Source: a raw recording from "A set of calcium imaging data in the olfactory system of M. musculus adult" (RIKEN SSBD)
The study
The authors use in vivo two-photon GCaMP imaging at several levels of the adult mouse olfactory system, comparing activity during nasal airflow (natural breathing, artificial sniffing or continuous flow) and during odors.

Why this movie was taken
It is one trial of a series on mechanosensory (airflow) responses, not chosen for what it shows. It films olfactory sensory neuron cell bodies in the olfactory epithelium of a living mouse; the site and use of an unnamed odor are inferred from a folder name. GCaMP (variant not recorded) brightens when calcium rises. Artificial sniffing is inferred at one cycle per 0.6 s. Stimulus times are not recorded; odor onset near 49 s is only an estimate from signal timing in sampled trials of the series. Both panels show the same 509 x 24 µm strip, 0.66 µm per displayed pixel. Top: fluorescence, lightly smoothed. Bottom: blurred dF/F against the 42-47 s mean (black no change; red, yellow, white increasing; blue, cyan decreasing). There are 282 frames, 0.106 s apart, each the mean of 3 scans, covering 30.0-59.8 s of a 60 s recording. Motion and bleaching are uncorrected; airflow may move the tissue.

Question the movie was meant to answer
Does fluorescence in these cell bodies change during artificial sniffing or the probable odor period, and if so, when and in which parts of the strip?

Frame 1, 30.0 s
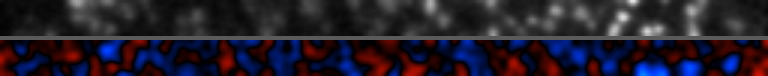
The olfactory epithelium senses the air passing through the nose. Each mature olfactory sensory neuron generally expresses one odorant receptor and extends a dendrite with cilia into the mucus. From other work, receptor activation raises cAMP, opens cyclic-nucleotide-gated channels and, with a chloride current, depolarizes the cell; spikes then open voltage-gated calcium channels, so somatic GCaMP reports mainly this downstream calcium. Some of these neurons also respond to pressure, apparently through the same cAMP pathway, so airflow alone might excite them. This trial asks whether cell bodies follow artificial sniffing, and whether a probable later odor recruits a different set.

At the start, the neurons show no coordinated activation. Compact, soma-sized GCaMP spots are brightest and most crowded toward one end of the strip, while the rest is dim; this probably reflects indicator level, resting calcium and focal depth, and does not by itself mean firing. Relative to the later 42–47 s reference, weak rises and falls are interspersed along the epithelium, and in the close-up they do not outline single cells, as expected from noise. The stronger decreases lie among the bright cells, where calcium may be lower than later, but slight tissue displacement would look the same.

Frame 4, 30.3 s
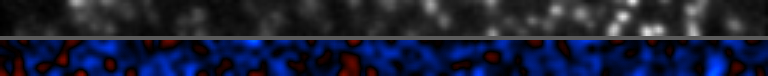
The neurons still show no cell-by-cell activation. Instead, GCaMP fluorescence dips by several percent in the dim tissue and somata along most of the epithelium. The middle slips slightly at 30.2 s, and the dim end joins by 30.3 s. The bright-cell end hardly takes part: it already sat a few percent below the later reference at 30.0 s and stays there.

The close bright pair does the opposite, brightening by roughly 10% while the surrounding tissue darkens. A shared fall in calcium is therefore unlikely. Neurons with different receptors would not be expected to lose calcium together, somatic GCaMP signals usually decay over several hundred milliseconds, and the dip also covers tissue between somata. A change in excitation or detection would move everything the same way. A slight shift of the nasal tissue through the focal plane can brighten some cells while dimming their neighbours, so it is the likeliest cause. Whether the dip returns every 0.6 s would test a link to sniffing.

The strong decrease over the bright pair has mostly gone within these 0.3 s, which weakens the earlier suggestion of lower calcium there.

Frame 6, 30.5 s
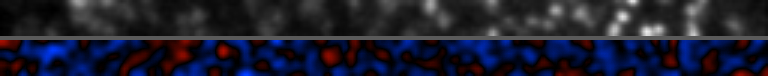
The neurons still show no cell-by-cell response, and the shared dip in GCaMP fluorescence is now lifting. It is at its deepest at 30.4 s and about half recovered by 30.5 s, when weak rises and falls are mixed again, with patches back above reference in dim tissue of the sparsely labelled half. These weak rises do not settle on particular somata and change place from one frame to the next, so they do not look like neurons beginning to fire. The bright cell bodies keep their positions and nearly the same brightness.

The dip has therefore lasted about 0.3 s and is not quite over. A fall and recovery this quick, shared by cells and the dim tissue between them, still fits a small focal shift better than calcium being cleared and refilled in many neurons together. The duration could fit part of a 0.6 s sniff cycle, but a single dip cannot show that it follows airflow.

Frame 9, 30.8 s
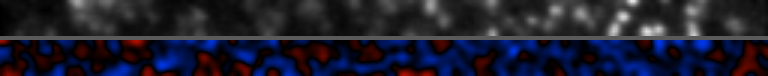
The neurons still show no cell-by-cell response. After the shared dip, GCaMP fluorescence returns close to the reference, with weak rises and falls mixed along the epithelium at 30.6–30.7 s. By 30.8 s, weak decreases again predominate through the middle and toward the bright-cell end, though less uniformly than at 30.3 s. This is roughly 0.6 s after the first dip began, so it could be the next sniff cycle moving the tissue, but one faint frame is only a hint. A brief rise in dim tissue toward the sparsely labelled end at 30.7 s is mostly gone one frame later, too quickly for a typical somatic GCaMP transient.

The close bright pair again moves opposite to the tissue around it. It darkens to about 10% below reference at 30.6–30.7 s, just as the dim tissue recovers, and brightens again as the tissue slips at 30.8 s. Two neighbouring groups changing in opposite directions within 0.1–0.2 s are hard to explain by calcium or by excitation strength. The cells probably move into and out of focus, so the pair's low readings say little about its calcium.

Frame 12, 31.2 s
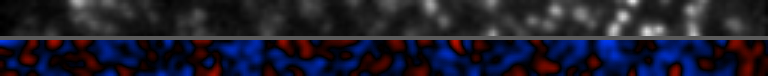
The neurons still show no cell-by-cell activation, but the shared GCaMP dip returns. The weak decreases of 30.8 s spread over most of the epithelium at 31.0–31.1 s, are especially continuous in dim tissue toward the sparsely labelled end, and break up into mixed rises and falls by 31.2 s. The bright somata keep their arrangement throughout.

This second dip follows the first by about 0.6 s, whether judged from its onset or its recovery, which matches one inferred sniff cycle. Two dips do not establish a rhythm, however, and the animal's own breathing could also move the tissue. A fall that again recovers within a few tenths of a second and includes tissue between somata still favours movement over calcium loss in many neurons.

The close pair returns close to reference at 31.1 s, when the tissue is darkest, and drops again at 31.2 s as the tissue recovers. This is the same opposite swing as in the first cycle, which strengthens the case for cells shifting through the focal plane.

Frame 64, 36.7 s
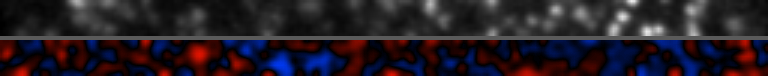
The olfactory sensory neurons still show no population-wide calcium response, but the shared dip has become a regular rhythm. GCaMP fluorescence falls along most of the strip every 0.60 s through about nine cycles, most recently at 35.7–35.8 and 36.4–36.5 s, and each time jumps back within about 0.1 s to mixed or slightly raised values. This matches the inferred sniff cycle. Other trials of the same series show the same rhythm at the same recording times, which the animal's own breathing or pulse would not do, so artificial sniffing is very probably the driver. The close bright pair keeps swinging the opposite way, so airflow rhythmically shifting the tissue through focus remains the likeliest mechanism.

One dim soma in the sparsely labelled half stands out by reading clearly high at 36.0–36.1 and 36.6–36.7 s. It follows the sniff rhythm, returning to the reference at 35.7–35.8 and 36.5 s, but averaged over each cycle it sits modestly high. Slightly raised calcium in that neuron is possible, but a small lasting offset from its 42–47 s position could look the same, and drifts of similar size occur there in other trials.

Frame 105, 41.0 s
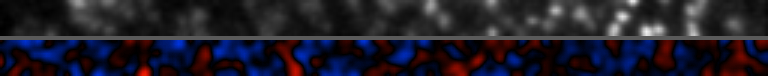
The olfactory sensory neurons have stayed in the same state: no soma has developed a sustained calcium rise, and the bright cells keep their arrangement and nearly their brightness. GCaMP fluorescence still swings together across many cells and the tissue between them, low at 40.0 s, raised at 40.2–40.3 s, low again at 40.6–40.7 s and back up by 40.8–40.9 s. The 0.6 s rhythm of sniffing therefore continues without change.

The common swing is stronger toward the sparsely labelled end and, as in the earlier cycles, nearly cancels over the bright-cell end because bright somata there run against it. The close pair is high at 40.0 and 40.6–40.7 s and low at 40.2 and 40.8–40.9 s, the mirror image of the dim tissue. Neither a uniform change in excitation nor a changing background signal produces opposite signs in neighbouring cells, so this favours airflow tilting or shifting the tissue. A small calcium component beneath the movement cannot be excluded.

The dim soma that read high at 36.2–36.7 s stays slightly raised until about 38 s and then fluctuates around the reference. Its calcium may have settled, but a passing focal offset is as likely.

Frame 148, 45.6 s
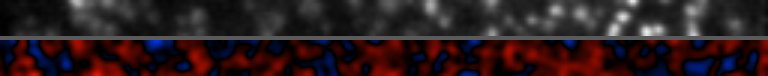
The olfactory sensory neurons remain in the same state: the bright somata keep their arrangement and brightness, and no cell body stands out with a rise that outlasts a cycle. This stretch lies inside the 42-47 s reference, so dF/F averages near zero by construction. A steady calcium level that sniffing had already set would be hidden in the baseline, and only fluctuations can be judged here.

GCaMP fluorescence still swings in common, low at 44.7-44.8 s, raised at 45.1 s, low again at 45.5 s and raised by 45.6 s. That remains compatible with a 0.6 s sniff cycle. At 45.5 s much of the dim tissue is low while part of the bright-cell end reads high, which again argues against uniform excitation change alone and suits uneven tissue movement, probably from airflow. The jump from low to high within about 0.1 s, including tissue between somata, makes synchronized calcium entry less likely, though a small airflow-driven calcium signal cannot be excluded.

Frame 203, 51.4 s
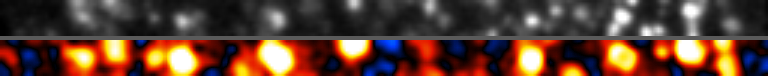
A scattered subset of olfactory sensory neurons has switched into a sustained high-calcium state, the first clear cell-by-cell response here. Three cells lead at 48.4–48.6 s: two dim somata in the sparsely labelled half and one bright soma at the other end. By about 49.2 s roughly a dozen soma-sized areas along the whole strip have joined. Most pass half of their final level between 48.9 and 49.7 s and are at or near their highest at 51.4 s, with no decay yet. Several were barely visible at 45.6 s and are now distinct cell bodies. The bright close pair stays near reference although other bright somata beside it respond, so resting brightness did not predict responsiveness.

Such selectivity suits an odor activating only neurons with suitable receptors, the most sensitive perhaps first as the odor builds up, with continued drive keeping somatic calcium elevated. The same cells respond at nearly the same times in other trials, so a timed stimulus is the cause rather than spontaneous firing. The estimated 49 s odor time came from such signals, so it does not identify that stimulus.

The weak common swing persists between somata, raised at 50.4–50.6 and 51.0–51.1 s, at its earlier rhythm, so an obvious change in sniffing is not seen. These cells stay high through the whole cycle, so movement alone cannot explain them.

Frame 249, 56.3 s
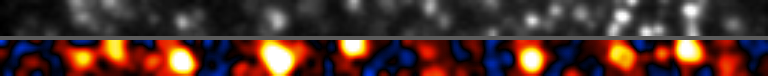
The odor-responsive neurons are now relaxing, at clearly different rates. Calcium peaked at about 51–52 s. By 55–56 s the strong responders still hold roughly 70–90% of their peak rise, and five soma areas along the strip remain saturated in dF/F. Weaker areas, including those beside the strong cells toward the sparsely labelled end and several near the bright-cell end, have mostly dropped to about 30–60%. The lower level holds throughout the sniff cycle, so it is a slow decline. No new strong responder appears, though a dim patch beside one strong cell has risen late to a modest level.

The bright close pair stays within a few percent of its reference, and non-responding tissue falls only a few percent, so bleaching or drift accounts for little of this. Weakly driven neurons may be falling back as odor thins or ends, or as they adapt; in other work, calmodulin-dependent feedback attenuates the cyclic-nucleotide-gated channels during prolonged cAMP exposure [PMC7198493].

The common swing continues, raised at 55.2 and 55.8–55.9 s and low at 55.5–55.6 and 56.2 s. In the strongest cells it is about as large, relative to their brightness, as before the response, so it shows no clear added sniff-locked calcium.

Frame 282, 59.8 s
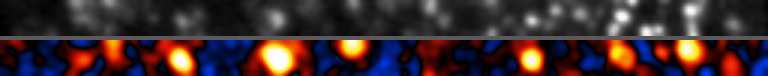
The odor-responsive neurons are still in a raised-calcium state as the recording ends, but all the clear responders continue to relax. The same somata remain raised and no new strong responder appears. The strong cells now hold about half to four fifths of their peak rise. Most weaker ones keep a third to a half or less, and one at the bright-cell end is almost back to baseline. The saturated core of several strong cells shrinks between 56.3 and 59.8 s, and it is still smaller at the raised phase near 59.4 s, so the swing alone does not explain it. The strongest cell, in the sparsely labelled half, stays saturated although it too has lost about a quarter of its rise. The bright close pair remains flat, so bleaching or drift contributes little. Adaptation or thinning odor could cause the relaxation.

The common swing persists, low at 58.6, 59.1–59.3 and 59.7–59.8 s, again at the sniff period. Responder edges and tissue between somata vary together, so movement remains likelier than sniff-locked calcium.

Overall, this trial shows a selective, sustained response in the probable odor period, while any airflow-driven calcium signal remains unresolved from movement.

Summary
Each mature olfactory sensory neuron generally expresses one odorant receptor. Binding opens cAMP-gated channels, and depolarization and spiking then raise somatic calcium, which GCaMP reports. Airflow may also excite some of these cells. From 30.0 s to about 48.4 s, no soma developed a clear sustained rise. Fluorescence instead swung by several percent every 0.60 s, in cells and in the tissue between them. The rhythm has the same timing in three other trials of the series, so artificial sniffing rather than the animal's own breathing or pulse probably drives it. The close bright pair swings the opposite way to the dim tissue, which points to movement through the focal plane.

At 48.4–48.6 s three neurons left baseline, and by about 49.2 s roughly a dozen scattered soma areas were rising, as expected if an odor recruits only neurons with suitable receptors. They peaked at about 51–52 s and then all the clear responders declined: by 59.8 s strong ones kept about half to four fifths of their peak and weaker ones mostly a third to a half or less, probably through adaptation or thinning odor. The bright close pair never clearly responded and stayed flat, so bleaching explains little of the decline.

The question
Partly answered. In the probable odor period, calcium rises clearly in scattered somata along the whole strip, starting at 48.4 s, and the frames at 51.4 and 59.8 s show which cells respond and that most stay raised. The same cells respond at nearly the same times in the other trials, so a timed stimulus is responsible. Because the 49 s estimate came from such signals, they cannot confirm odor identity or timing.

For sniffing, fluorescence clearly follows the 0.6 s cycle, but whether calcium does is unresolved. Frames from 30.0 to 45.6 s show no selective, lasting rise, and opposite swings in neighbouring cells are best explained by movement, although small calcium signals could be hidden. The movie includes no identified airflow-off period, so a steady sniff-driven level would be missed.

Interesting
1. Several strong responders were dim beforehand, while the bright pair stayed near reference and other bright cells beside it responded. Resting brightness may reflect indicator level or focus more than receptor tuning. I am fairly sure of the mismatch, but not its cause. An odor panel, adenylyl-cyclase activation with forskolin and a structural marker would show whether the bright pair can respond.

2. Calcium outlasted its onset by about 11 s in the strongest cells, while most weaker ones relaxed faster, one of them almost to baseline. The same cell-by-cell differences recur in the other trials, so they are properties of the cells or their odor access rather than chance. Receptor affinity, adaptation or odor clearance could differ in effect between cells. Measured odor concentration and a dose series would separate these explanations.

3. The sniff-locked swing was strongest toward the sparsely labelled end and reversed in the close pair and some other bright somata, with the same map in each trial. Airflow probably deforms or tilts the epithelium locally, which could matter for mechanosensing. Confidence in movement is fairly high; whether calcium adds to it is open. A calcium-insensitive red marker, recorded airflow and cyclic-nucleotide-gated channel knockouts would separate the two.

